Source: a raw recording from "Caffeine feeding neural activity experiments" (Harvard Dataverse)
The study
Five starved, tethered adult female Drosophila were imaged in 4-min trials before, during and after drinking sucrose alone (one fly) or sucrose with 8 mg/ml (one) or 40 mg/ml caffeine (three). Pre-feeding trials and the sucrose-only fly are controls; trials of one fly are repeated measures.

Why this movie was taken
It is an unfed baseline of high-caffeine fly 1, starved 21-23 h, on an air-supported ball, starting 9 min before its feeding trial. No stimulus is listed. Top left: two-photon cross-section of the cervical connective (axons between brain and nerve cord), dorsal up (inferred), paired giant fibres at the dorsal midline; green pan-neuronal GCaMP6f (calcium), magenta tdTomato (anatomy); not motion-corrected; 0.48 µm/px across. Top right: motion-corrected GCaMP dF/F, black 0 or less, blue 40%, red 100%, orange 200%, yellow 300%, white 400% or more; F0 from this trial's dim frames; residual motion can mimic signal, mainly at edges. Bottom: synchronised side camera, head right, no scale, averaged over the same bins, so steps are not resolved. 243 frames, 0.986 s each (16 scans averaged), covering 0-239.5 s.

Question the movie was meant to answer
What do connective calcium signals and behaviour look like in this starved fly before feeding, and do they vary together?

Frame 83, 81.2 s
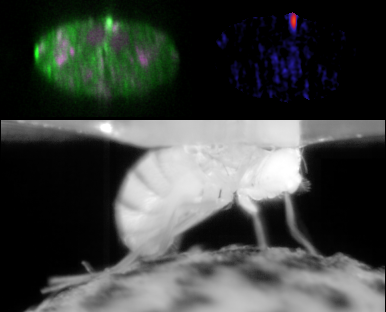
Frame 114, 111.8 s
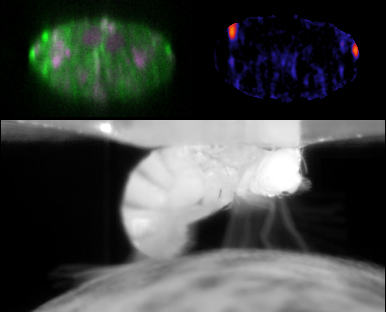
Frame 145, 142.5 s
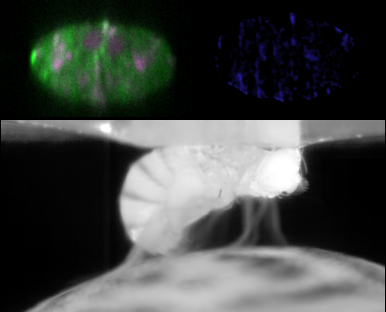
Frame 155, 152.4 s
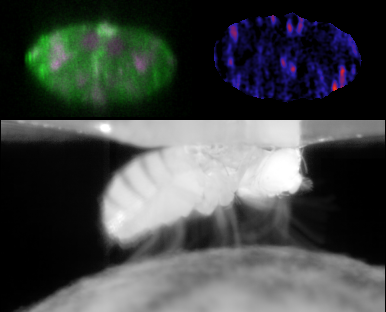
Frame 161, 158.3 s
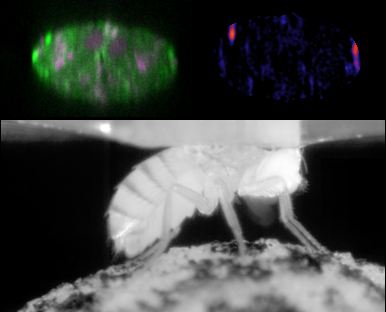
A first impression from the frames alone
A single dorsal midline axon bursts with hind-leg strokes over the bent abdomen, even without walking. Seen: during the 79-146 s bend this one profile switches on and off repeatedly (81, 93, 99, 113-116, 128, 131-137, 144 s) while the abdomen stays bent. The clearest case is 115.8 s: forelegs planted, ball nearly still, hind legs folded against the abdomen with faint strokes behind it, and the profile brightens in raw GCaMP as well as dF/F. It is nearly dark at 122.7 and 142.5 s in the same posture. Inference: it carries a command for, or feedback from, posterior grooming strokes rather than walking or tonic posture. One-second bins cannot order command and feedback.

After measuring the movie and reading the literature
A dorsal nerve spot flashes with hind-leg sweeps
In one bout of one starved fly, a small spot at the top of the neck nerve lit up in 7 of 8 bursts of high hind-leg sweeps behind its curled abdomen, but it also lit up at times with no sweep, and no second fly confirms the link.

For about 66 s this starved fly kept its abdomen curled under, mostly on a spinning ball, with its hind legs trailing low behind. Now and then the hind legs swept high behind the abdomen, leaving faint arcs in the averaged side view. A small profile at the dorsal edge of the connective flashed on and off during the same period.

What could not be tested comes first. Full-rate leg tracking, order of signal and stroke, and axon identity are out of reach here. Replication in another fly was tried and did not succeed: 0 of 3 other flies confirm the link.

The flashing is real. dF/F swings from 0 to about 205%. In the registered two-colour view GCaMP more than doubles between dim and bright bins while tdTomato rises about 5%, with a weak tdTomato correlation (rho 0.28), and the change is confined to one of two adjacent spots.

The link to strokes holds in this one bend: 7 of 8 stroke bouts contain a bright bin, 17 of 22 stroke bins are bright against 10 of 42 others, and rho is 0.61, best of 64 shifts at zero lag. Abdomen angle, ball sharpness and forelegs do not predict the profile, and with the abdomen bent it can be near zero (frames 110-114, 123-127), so tonic posture is excluded.

Much counts against a dedicated posterior-grooming channel. Three of 11 bright bouts have no stroke; the profile also fires outside the bend without rear strokes. The first half of the bend alone is not significant (rho 0.20) and one shift ties the overlap test. Whole-connective activity rises with strokes too, and scattered other pixels correlate equally. Walking is poorly separated: only frame 118 has strokes with a nearly still ball. Whether the sweeps are grooming or flailing cannot be seen.

The same fly after caffeine gives modest support, 121% against 54% in 10 stroke bins of 110 bent bins selected afterwards, but no relation over all later bins.

Processing: one-second averaging of scans and camera merges events up to a second apart, so lag zero says nothing about order, and it may hide fast strokes. It would not by itself make flashes in green and not red. The dF/F display is clipped at zero and the raw green saturates. The movie is the whole trial, so excerpting is not a concern; choosing this bend and these windows is.

Nearest opened paper: Aymanns et al. found no descending axon best encoding posterior movements, which were rare, and walk axons that co-varied with them. What remains new is one candidate profile in one fly. Hermans et al., in the passages read, analyse whole-connective caffeine waves.

Commitment: a genuine axonal signal in vigorous posterior movement, probably broader than strokes.

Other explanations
1. Shared slow state or chance alignment of few bouts, about 20%. For: 8 stroke bouts in one bend, first half not significant, one tying shift, analysis windows chosen after seeing the movie. Against: brief coincidences at 95, 101, 146; partial rho 0.60; two neighbouring profiles unrelated.

2. Stroke-specific command or feedback axon for posterior grooming, about 15%. For: 17 of 22 stroke bins bright, lag 0, frame 118. Against: 3 of 11 bright bouts without strokes, events outside the bend, other flies not confirming.

3. Motion, focus or edge artefact, about 5%. For: dorsal edge, image shift with strokes, weak tdTomato correlation. Against: tdTomato changes about 5% where GCaMP more than doubles; the adjacent spot is unaffected.

4. Walking or tonic posture alone, about 5%. For walking: the ball is blurred in nearly all bend bins, so it is hardly tested. Against: profile near zero at 110-114 and 123-127 with the abdomen bent and the ball blurred; no relation to ball sharpness (p 0.33).

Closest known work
Nearest: PMC9605690 (Aymanns et al. 2022; opened, passages read). Same: axons in the connective section related to behaviour, with a class of posterior (hindleg and abdominal) movements. Differs: no descending axon best encoded posterior movements; the behaviour was rare, weakening power; walk-encoding axons co-varied with it. Descending axons only. What is left as new: a candidate profile, in one fly, flashing with rear strokes during an abdominal bend. A walk-related axon that is also active in posterior movements would fit their result and is not excluded.

PMC10076225 (Chen et al. 2023; opened, passages read): ascending axons related to nine behaviours including abdominal grooming and hindleg rubbing, which were rare and absent for some lines. No such dorsal axon in the passages read.

PMC6197219 (Chen et al. 2018; opened, passages read): coronal connective imaging of moonwalker axons with walking; different behaviour.

PMC9411199 (Hermans et al. 2022; opened, passages read): matching paper, above.

PMC4599031 (not opened, abstract only): command circuit for antennal grooming; other body part.

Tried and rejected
Motion or focus artefact: unlikely by the tdTomato control, though tdTomato correlates weakly with the profile. Whole-connective brightness: related to both, does not remove the link. Abdomen angle, ball sharpness, forelegs: no relation to the profile. Two neighbouring dorsal profiles as carriers: no. Stroke specificity: rejected. Site uniqueness: rejected, other pixels correlate as well with strokes. A general stroke detector was dropped because the straight abdomen enters its mask and it saturates in the sucrose fly; the fixed-window index used instead misses faint strokes (other4, frames 204-206).

